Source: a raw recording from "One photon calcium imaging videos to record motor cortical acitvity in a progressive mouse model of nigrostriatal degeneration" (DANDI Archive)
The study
The authors use MitoPark mice, which progressively lose nigrostriatal dopamine neurons, and control mice. They image primary motor cortex (M1) repeatedly at several ages while the animals move freely and perform a reach-to-grasp task.

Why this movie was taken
It is one of many recordings in this longitudinal collection, not chosen for what it shows. It comes from MitoPark mouse ncb1899 at the 18-week age point. Virally delivered CaMKII-GCaMP6f labels excitatory neurons, listed as layer 5 intratelencephalic (IT) cells, and brightens as calcium rises when a neuron fires. A head-mounted one-photon microscope views M1, contralateral to the dominant paw, from the side through a prism lens. Left: fluorescence, with out-of-focus glow; any blood vessels look dark. Right: same field, local change from baseline (dF/F minus its blur, scaled -0.5% to +6.4%); active neurons flash bright, but vessel edges can also show with motion. The clip is a 59.45 s excerpt (raw frames 12013-13209 of 18084, 20 Hz), 7 raw frames averaged per frame, about 0.35 s apart, so fast events are blurred. No motion or bleaching correction; reach times and scale not given; orientation may be rotated or mirrored.

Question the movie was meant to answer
What activity do M1 neurons show during a reach-to-grasp session at this age, for comparison with other ages and controls?

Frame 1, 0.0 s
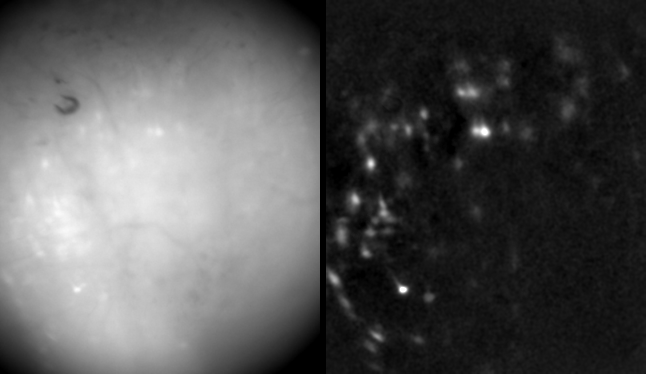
The system is a patch of primary motor cortex contralateral to the dominant paw, where layer 5 IT pyramidal neurons express GCaMP6f. These cells integrate thalamic and cortical input and project to other cortical areas and the striatum, where, in other work, midbrain dopamine adjusts corticostriatal signalling and motor learning. MitoPark mice progressively lose those dopamine neurons, so the recording asks what firing M1 still produces during reaching at 18 weeks. Spikes open voltage-gated calcium channels, and GCaMP6f reports the calcium rise, which outlasts the spikes by hundreds of milliseconds.

The excerpt opens with the network already active: a few dozen compact sources stand above baseline at once, mostly in a curved band along one side of the field, while much of the rest is quiet or has no labelled cells in focus. The strongest signals come from a closely spaced pair, probably two neighbouring somata, and from a single soma with a thin tapering process, probably a dendrite that also carries calcium. Such joint activity would fit shared drive during movement, but reach times are missing, so its cause is open. Elongated streaks at the field's edge could be neurites or motion at vessel borders.

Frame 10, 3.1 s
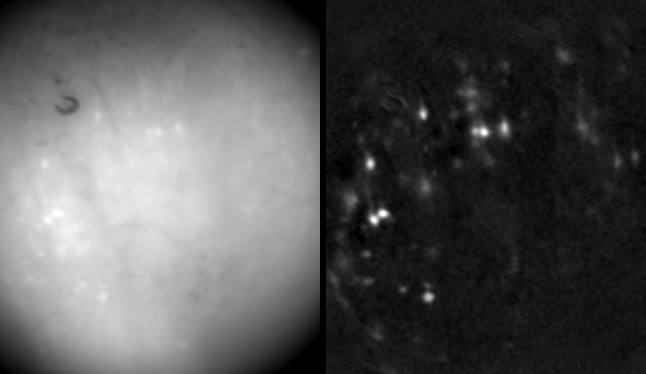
Over three seconds, the neurons carrying the activity change: many of the cells lit at the start fall back toward baseline while a smaller set takes over. The soma with the tapering process fades steadily, probably because its firing has slowed or stopped and calcium is being pumped out, while a neighbour beside it rises within about a second and stays bright. In the lateral band, one soma brightens by 0.7 s and the adjoining one follows by about 1.4 s, each with a thin process running in roughly the same direction. These are probably apical dendrites seen side-on through the prism.

The original bright pair stays active but weakens as a third cell next to it rises, and one soma higher in the band dims and then lights again. Opposite changes in adjacent cells argue against motion or a global brightness shift, though faint outlines at the dark mark suggest slight movement. The staggered onsets suggest partly distinct inputs; a link to reaching remains untested.

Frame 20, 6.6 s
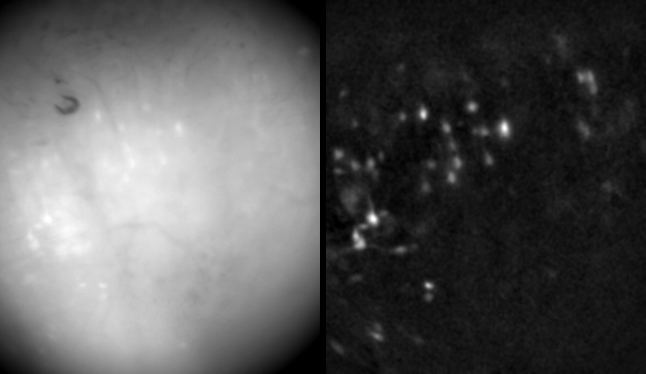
Activity keeps passing among neighbouring neurons, so the patch stays active while its membership changes within seconds. Beside the central pair, a tapering soma lights by 3.8 s together with the process leading from it, holds to about 4.9 s, then fades. A second soma with a roughly parallel process follows by 5.6 s. This repeated alignment strengthens the apical-dendrite reading; calcium there probably comes from backpropagating spikes, dendritic input or both.

In the lateral band, a third cell joins the bright pair to form a row. All three decline, then only the middle one rises again by 6.6 s, as a source just below switches on. In a separate pair farther down, the brighter role passes from one cell to its neighbour. Such selective restarts suggest partly independent firing rather than one shared burst, though some cells, such as the one next to the central pair, stay bright throughout.

A streak that appears by 4.9 s, crossing the dendrite direction, could be a neurite or an obliquely seen cell.

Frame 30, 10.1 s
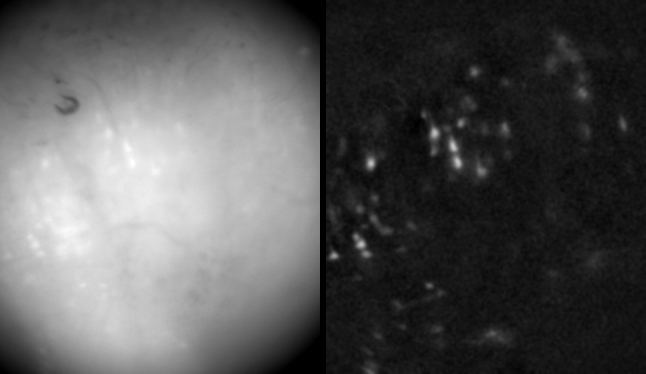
The centre of activity moves into a column of closely spaced neurons, which switch on quickly and keep firing while two strongly active cells flanking them wind down. A faint source in the column's middle brightens by 7.3 s and is among the strongest by 8.4 s, while the cells at its top and bottom weaken. An elongated neighbour, absent at 6.6 s, appears by 7.3 s and persists; another cell joins only at 10.1 s. The flanking cells fade over two to three seconds. That is the ordinary pace here, where most signals take between about one and a half and two and a half seconds to halve, so speed alone cannot show whether their firing tapered or simply stopped and left calcium and indicator to recover.

In the lateral cluster, a soma and its process dim by 8.4 s, leaving a hooked source beside it, perhaps a curved neurite or overlapping cells. The bright pair farther down also fades. Broad, dim patches elsewhere are probably out-of-focus cells or neuropil. Because most sources hold position, these exchanges favour changing firing over tissue motion.

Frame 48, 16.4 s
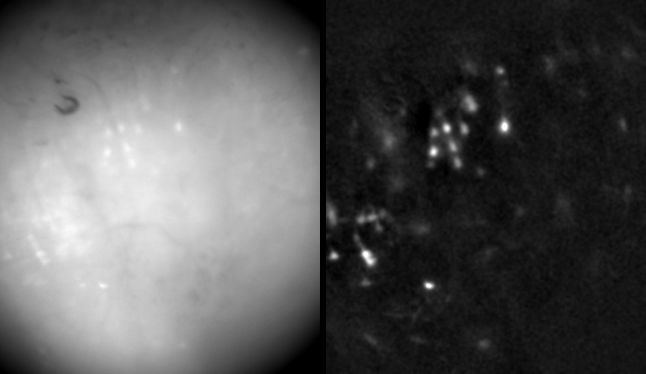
The central column becomes a larger sustained ensemble: by 11.2 s it has two adjacent rows of active neurons, and most stay bright to 16.4 s. Signals in this field usually halve within about two seconds, so a plateau lasting five seconds means these cells keep firing. Their peaks differ, however: a lower cell in one row strengthens by 13.3 s and stays dominant until 15.4 s, while the tapering soma beside the rows peaks near 11.5 s and then fades. This fits shared drive with cell-specific input or excitability.

Beyond the rows, one soma climbs from about 13.3 s to become one of the brightest, probably because its firing rate builds, while a more distant group fades. A lower soma fires strongly by 11.2 s, weakens to about a third, then switches on again between 15.0 and 15.7 s. In the lateral cluster, a soma and its aligned process revive by 15.4 s and strengthen further, supporting a soma-dendrite pair. Without reach times, neither the sustained nor the repeated firing can be assigned to movement or dopamine loss.

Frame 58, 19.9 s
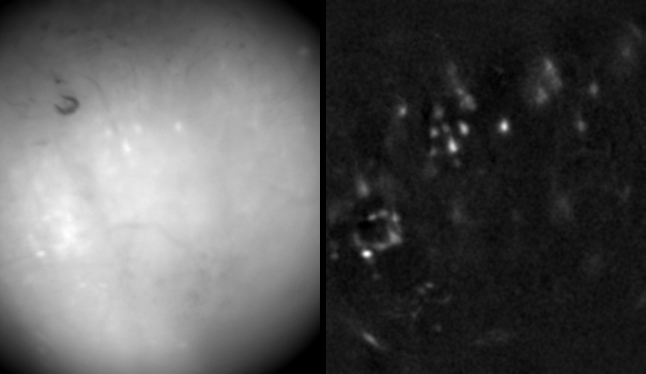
The central ensemble winds down unevenly, so its shared active state breaks up rather than ending at once. The lower cell of one row and the brightest cell at its top fade over about two seconds, while a neighbour in the other row dips, recovers by 18.2 s and peaks near 19 s; the cell below it rises only at 19.6-19.9 s. The tapering soma beside the rows stays silent, but two adjoining sources just above them take their turn, one peaking near 17 s and the other near 18 s. This supports cell-specific input or excitability on top of any shared drive. The isolated soma keeps firing strongly, weakening only in the last second.

In the lateral cluster, two touching bodies part ways: the upper brightens further to about 18.5 s while the lower loses half its signal by 17.8 s, and the aligned process dims over the same period. The process may therefore be the lower cell's dendrite, falling quiet with its own soma, rather than a dendrite that clears before a still-active one. A row above them peaks around 17.5 s, then an angular source strengthens beside it, completing a ring by 19.9 s. These are probably several cells and neurites, not one structure; blur subtraction may deepen the dark centre. A broad patch farther away also rises from 18.9 s, probably out-of-focus cells or neuropil.

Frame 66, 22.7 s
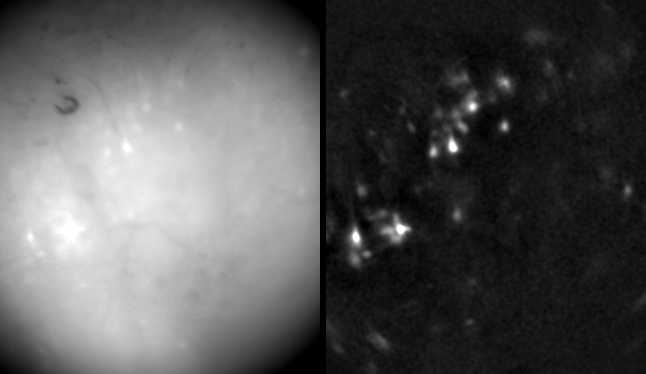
The patch shifts into a new active combination: the lateral cluster intensifies and activity spreads from the central ensemble into cells just beyond its top. The angular lateral source leads, climbing steadily from about 20 s to near its maximum by 21.7 s. A neighbouring soma follows, rising mainly between 21.7 and 22.4 s, with a long process aligned like the earlier apical dendrites. The lag of roughly a second argues against one synchronous burst, though both could share a slower input. The previously bright soma between them fades, so the ring breaks into separately behaving parts, supporting several cells and neurites rather than one structure. The star shape is probably a soma overlapping processes.

In the central ensemble, the upper cell of one row peaks near 21 s and declines, while the lower cell strengthens again and the cell beside it joins by 22.4 s. Two cells above them rise from 21.3-21.7 s as the broad distant group fades. The earlier wind-down was therefore a reorganisation, not an end. The isolated soma stays active throughout at a reduced level, probably through continued firing.

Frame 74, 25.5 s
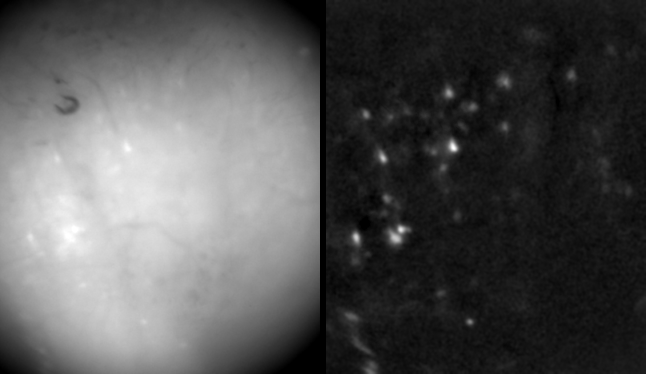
The active population thins and spreads out: much of the central ensemble falls quiet while scattered neurons toward the lateral band take over. The upper cell of one row and the cell beside the dominant lower soma fade over one to two seconds, but that lower soma stays bright throughout, so it probably keeps receiving drive or is more excitable than its neighbours. Between the two groups, a soma emerges faintly at 23.1 s, is strong by 23.8 s and remains active; another nearer the lateral cluster follows by 24.5 s, and several more brighten by 25.2-25.5 s. These staggered onsets again look like recruitment of individual cells rather than one burst.

In the lateral cluster, the star-shaped source weakens at its tip while its lower part stays bright, favouring at least two separately active cells over the earlier reading of one soma overlapping processes. Fine streaking around 23.8-24.5 s reflects a small tissue shift. The elongated sources at the bottom edge keep growing after the tissue has moved back, so they are more likely active cells or neurites seen stretched at the edge than products of that shift.

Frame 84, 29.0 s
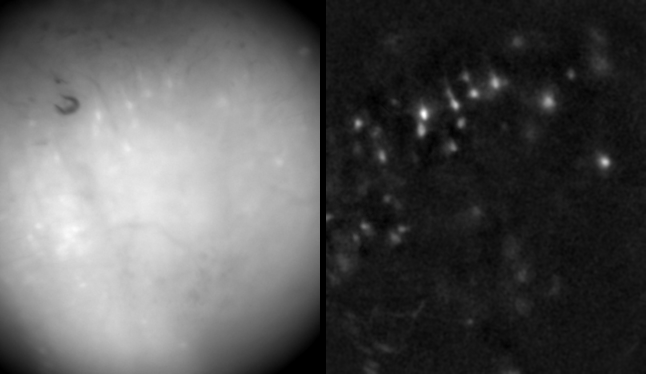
The active population shifts again, from the lateral cluster and the long-dominant lower soma to an arc of neurons along the top of the central ensemble. That soma stays strong to 26.6 s, with a faint process aligned like the earlier apical dendrites, then loses about half its signal over two to three seconds as the lateral cluster declines at a similar pace. Most cells here fade about this slowly, so the decline marks the end or slowing of firing without showing which.

Recruitment is staggered: one soma in the arc brightens by 26.2 s, its lower neighbour is distinct by 27.3 s, and the upper one reaches its highest level so far at 29.0 s. A cell farther along joins by 27.3 s, then a soma with a thin aligned process emerges by 28.3 s and strengthens. A distant soma climbs from 26.2 s and stays active, while another nearby dims. A lateral-band soma fades, then reactivates at 29.0 s. Opposing changes at fixed positions favour firing over motion; shared drive with cell-specific timing could explain them, but any reach link remains open.

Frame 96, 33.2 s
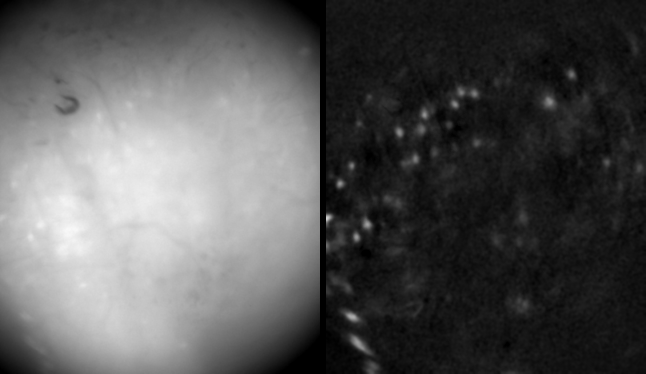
The active population peaks near 31.5 s and then subsides, with firing spreading from the arc into the lateral cluster before most cells weaken. In the central pair, the lower soma catches up with its neighbour by 29.7 s; both stay strong at 30.4 s, then decline over two to three seconds, the usual pace in this field. The soma with the aligned process peaks near 30.8-31.1 s. Soma and process then fall together, and the dimmer process drops out of view first, so it gives no sign here of separate dendritic behaviour.

In the lateral cluster, one soma rises by 29.7 s and weakens, then a tapered soma and its neighbours become prominent at 31.1-31.8 s. The distant isolated soma fades as another beyond the arc dips and recovers. Not all recruitment stops: a soma beside the central pair emerges by 32.9 s.

Two elongated sources at the bottom edge brighten from 32.2 s, and they show as fixed bright patches in the raw fluorescence too. The tissue shifts little then, so they are probably active cells or neurites stretched by the oblique view at the edge. Shared drive to the arc may be waning, but its behavioural cause is unknown.

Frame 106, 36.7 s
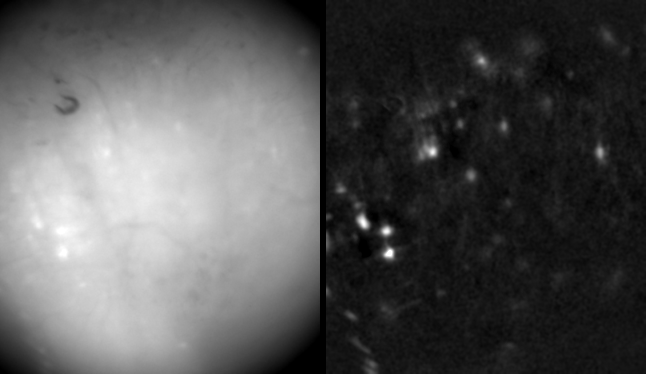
The patch passes through a trough, then restarts with a largely different set of neurons. The arc along the top of the central ensemble fades step by step, and by 35.0 s almost all of its somata are near baseline, although faint sources remain scattered across the field. Summed active signal is then about a third of its level at the start. Outlines at the dark mark show tissue shift near this low point, so slight defocus may exaggerate the dip. The elongated edge sources, after peaking by 33.6 s, also decay smoothly like active cells.

In the lateral cluster, one soma is already rising at 35.0 s. By 35.7 s two neighbours have joined, one with a long thin process that probably is an apical dendrite. That process loses more than half its signal within a second while its soma stays bright. In other layer 5 neurons, calcium events decay faster in dendrites than in somata, and low-frequency spikes attenuate along the dendrite [PMC6974354]; either would fit. A central soma appears by 35.7 s and strengthens as a source beside it rises, and a distant soma beyond the arc brightens from about 34.5-35 s. Several more isolated cells follow by 36.7 s.

The restart is gradual, with no more cells switching on per second than is average for this clip, so it does not need a common trigger.

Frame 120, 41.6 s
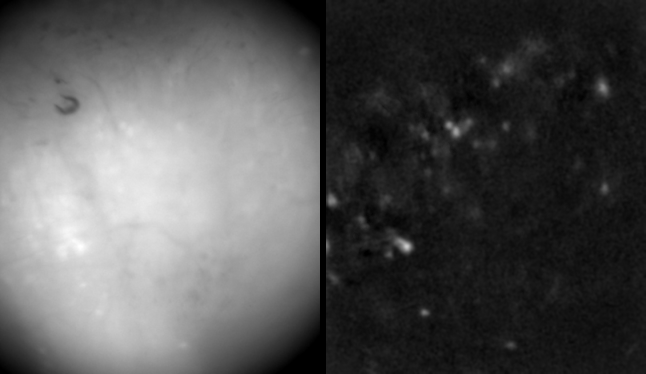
The restarted activity moves through the patch and then collapses into the deepest lull so far, at about 40.6-41.3 s, when almost no source is strongly lit. The lateral trio stays strong to about 38 s and then halves over roughly two seconds, the usual pace here. A neighbouring elongated source emerges faintly by 39.2 s and is the cluster's brightest by 41.6 s, perhaps a soma with its proximal dendrite, so firing is already returning as the lull ends.

In the central group, the leading pair is joined at 37.8-38.5 s by a soma on one flank and another above. The upper soma peaks near 39.9 s, then weakens as an adjoining cell becomes the brightest by 41.6 s. Farther out, one isolated soma fades by 39.2 s as another rises and persists. These local handoffs fit cell-specific timing on top of a falling common level of activity. Tissue displacement through the lull is small, so the drop is probably a real fall in firing, though its behavioural cause remains unknown.

The edge streaks fade away smoothly by 40.9 s, at about the pace of neighbouring cells and without a matching displacement. That favours calcium signals in cells or neurites at the edge over motion.

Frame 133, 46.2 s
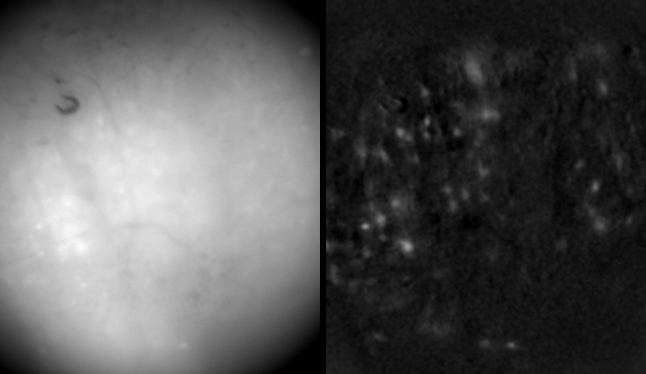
The active population first strengthens, then breaks into many weaker, scattered sources. In the central group, the dominant soma intensifies by 42.3 s as neurons on both flanks join. One of these has a short aligned process, probably a proximal dendrite. A soma farther below switches on at 42.3 s and is strong by 43.0 s. As this group fades, a neighbour of that lower soma takes over by 44.8 s and a third cell joins by 45.5 s, before all three decline by 46.2 s. This local handoff again suggests shared drive with cell-specific timing.

The lateral elongated source outlasts these changes, so its cell probably keeps firing, while a compact soma beside it appears by 44.1 s and stays active. The isolated distant soma weakens after 43.0 s as others beyond the arc brighten by 46.2 s.

Outlines around the dark mark at 43.0 and 46.2 s indicate movement, so the faint late sources may overstate recruitment. Whether the animal was reaching is unknown.

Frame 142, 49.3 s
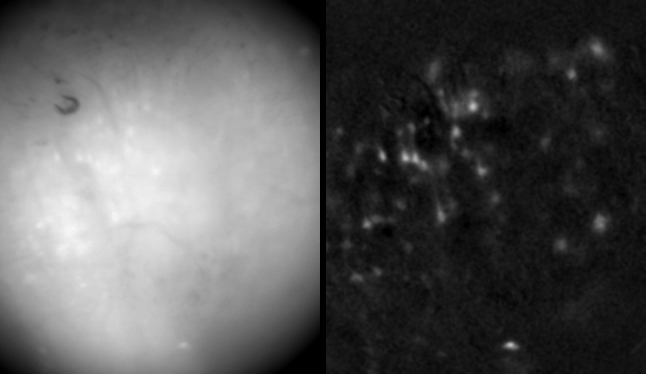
The scattered activity condenses into one set of neurons, which hands over to another within about two seconds. By 46.9 s, well-separated cells are up: a lateral soma with a long apical-type process, a pair near the dark mark, a tapering central soma and a group above it. The number of cells switching on then is only average for this clip, so the overlap could be chance; more join around 48.3-49.0 s. In the lateral cluster, the process fades by 48.3 s as the somata at its base weaken and the brighter role passes from one to the other, so the dendrite is probably just following its cell.

As the pair near the mark fades, a soma on its lateral side strengthens at 48.3 s, and a row of three cells is distinct by 49.0 s. The row also appears in the raw fluorescence, supporting real firing. A soma with a thin process then emerges, while two distant somata, faint at 48.3 s, strengthen. The tapering soma weakens but persists. A compact source at the bottom of the field, faint until now, doubles its signal over the interval and keeps building, so that cell's activity rises slowly and independently of the handovers.

Sources along the vessel edge at 49.0-49.3 s are less secure, because movement could brighten that border. The link to reaching remains unknown.

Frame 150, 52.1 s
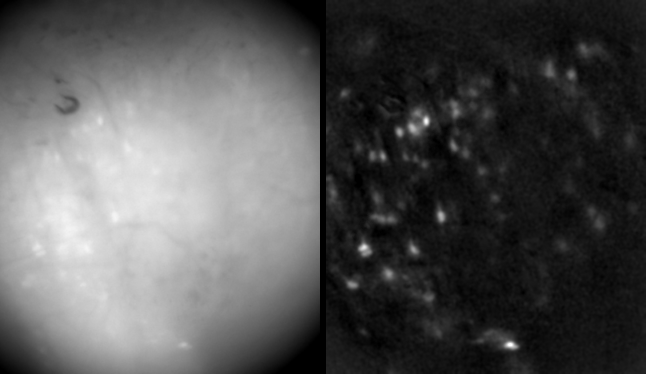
The network hands over abruptly: a slowly changing ensemble winds down as two separate groups switch on within about 0.7 s. First, the upper central group peaks near 49.7 s and dims, and a diagonal chain of cells brightens to about 50.7 s. The tapering soma and its short process are strongest at 50.7-51.1 s, so that cell probably fires through the handover before weakening.

Near the dark mark, the row of three fades while a faint patch at 51.1 s becomes a ring of bright sources by 51.8 s. One side of the ring then intensifies by 52.1 s, which suggests several adjacent somata rather than one cell. Over the same step, at least four somata in the lateral band rise. New bright spots in the raw fluorescence at the ring and the brightest lateral soma support real firing. Near-coincident onset at separate sites suggests renewed shared drive, though its relation to reaching is unknown.

The arc growing beside the persistent source at the field's bottom could be a neurite or motion.

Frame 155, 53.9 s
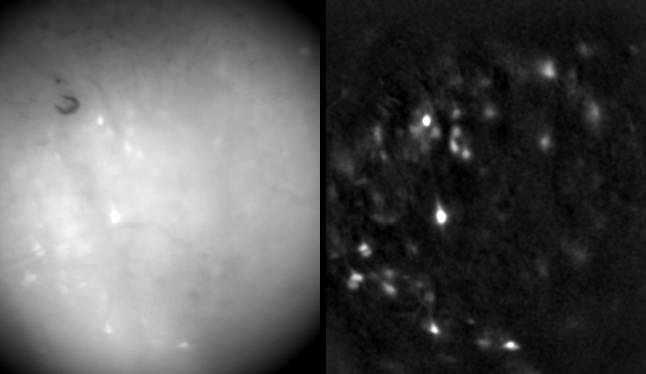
The network climbs to its highest level of activity so far, as a few neurons fire very strongly and others keep joining. Most of the cells active at 52.1 s are still active at 53.9 s, slightly more are gained than lost, and the number of strongly lit ones roughly doubles. The central tapered soma that weakened during the handover jumps back between 52.1 and 52.5 s and then holds a plateau, which needs repeated spikes, while its thin apical-type process goes on brightening to 53.9 s, probably as spikes keep invading the dendrite. In the ring near the dark mark, one soma climbs steadily over about two seconds while most of the others dim, which supports the reading of several adjacent cells.

Recruitment continues locally: beside the ring, two somata strengthen and a third joins by 53.9 s, while in the lateral band a second soma joins its neighbour by 52.8 s. Farther down, a soma emerges at 53.2 s and is strong by 53.5 s. Matching spots in raw fluorescence support real firing in the strongest cells. The bottom arc fades while its compact neighbour persists, so the two are at least partly separate signals.

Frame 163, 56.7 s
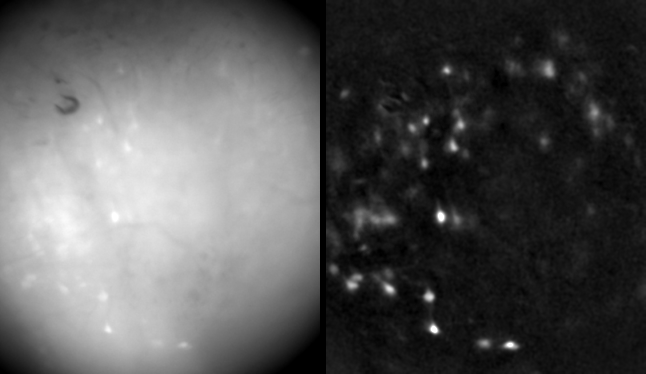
The network stays at its high level of activity, adding strongly firing neurons while local roles change hands. The central tapered soma holds a steady signal, yet its apical-type process, at its brightest near 54.2 s, has lost more than half by 56.7 s. In other layer 5 neurons, somatic events often fail to reach the dendrite, probably when back-propagating spikes come at low frequency [PMC6974354], so fewer spikes may be invading while the soma stays active. A dimmer source beside the soma emerges by 54.9 s and persists, perhaps a slightly out-of-focus cell.

In the ring near the dark mark, the dominant soma weakens over about two seconds. An adjoining soma rises by 54.9 s and then fades, as a smaller cell below strengthens by 56.7 s. This supports several separate cells. In the lateral band, a faint soma becomes strong by 55.3 s as a nearby pair declines, and the soma below it dips and then recovers. Its matching spot in raw fluorescence supports real firing.

A broad patch builds gradually from 55.3 s, more like combined neuropil and out-of-focus cells than one soma. Outlines at the dark mark show movement, so part of this rise could be motion. Any reach link remains unknown.

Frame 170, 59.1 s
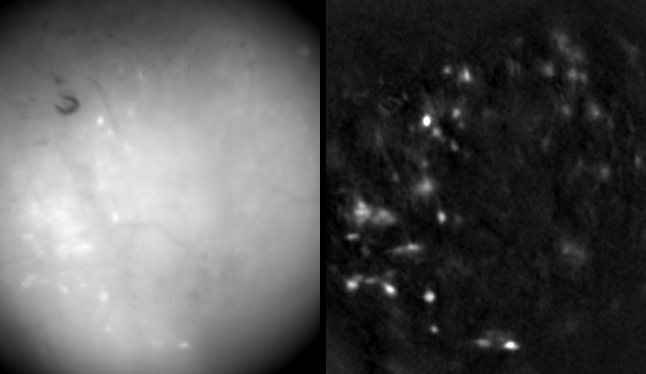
The network remains highly active overall while its strongest firing passes from the central tapered soma back to the group near the dark mark. The tapered soma holds to about 57.4 s, long after its process has dimmed, then loses over a quarter of its signal by 59.1 s, the ordinary pace of decay here, so its firing has slowed or stopped. One soma in the ring strengthens from 58.1 s and dominates by 58.8 s; a neighbour emerges by 57.4 s, while a cell on the ring's far side weakens. Above them, the brighter role passes between two adjacent cells. In the lateral band, the lower of two strong somata fades but its neighbour keeps firing, and the compact source at the bottom of the field stays bright throughout.

Between these groups, a diffuse source grows from 58.1 s, probably a slightly out-of-focus cell. An elongated source crossing the dendrite direction builds from 58.4 s. Both it and the dominant ring soma show in raw fluorescence, supporting real firing. The broad patch now has a sharper bright spot, so it may include a distinct cell as well as neuropil.

Neither a reach link nor a dopamine-loss effect can be judged from this clip alone.

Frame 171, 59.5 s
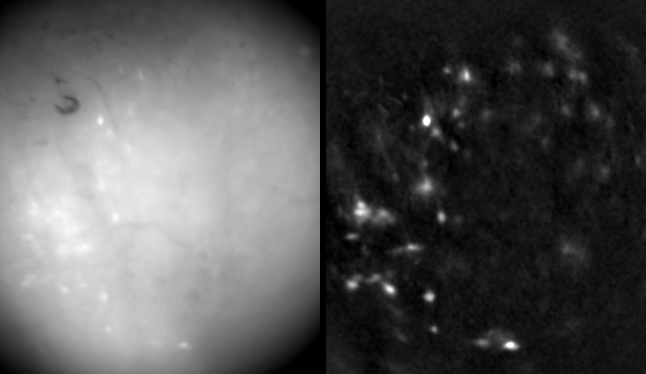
The network holds nearly the same active set over this last third of a second, so firing continues without another handover. The dominant soma near the dark mark stays intense, and a faint process extending from it is slightly clearer, perhaps its dendrite. The diffuse source below it also persists. Several cells between and beside these dim slightly, but over one 0.35 s step that could be calcium clearing after fewer spikes or ordinary flicker.

The clearest change is in the broad patch, where two adjoining spots brighten within the haze. This supports the earlier suggestion that distinct cells sit within it, probably at least two, over neuropil and out-of-focus signal. The elongated source crossing the dendrite direction no longer builds, so its rise has levelled off. Faint streaks nearby may be neurites or slight tissue movement. The clip therefore stops during ongoing activity, not at an endpoint of the network's response.

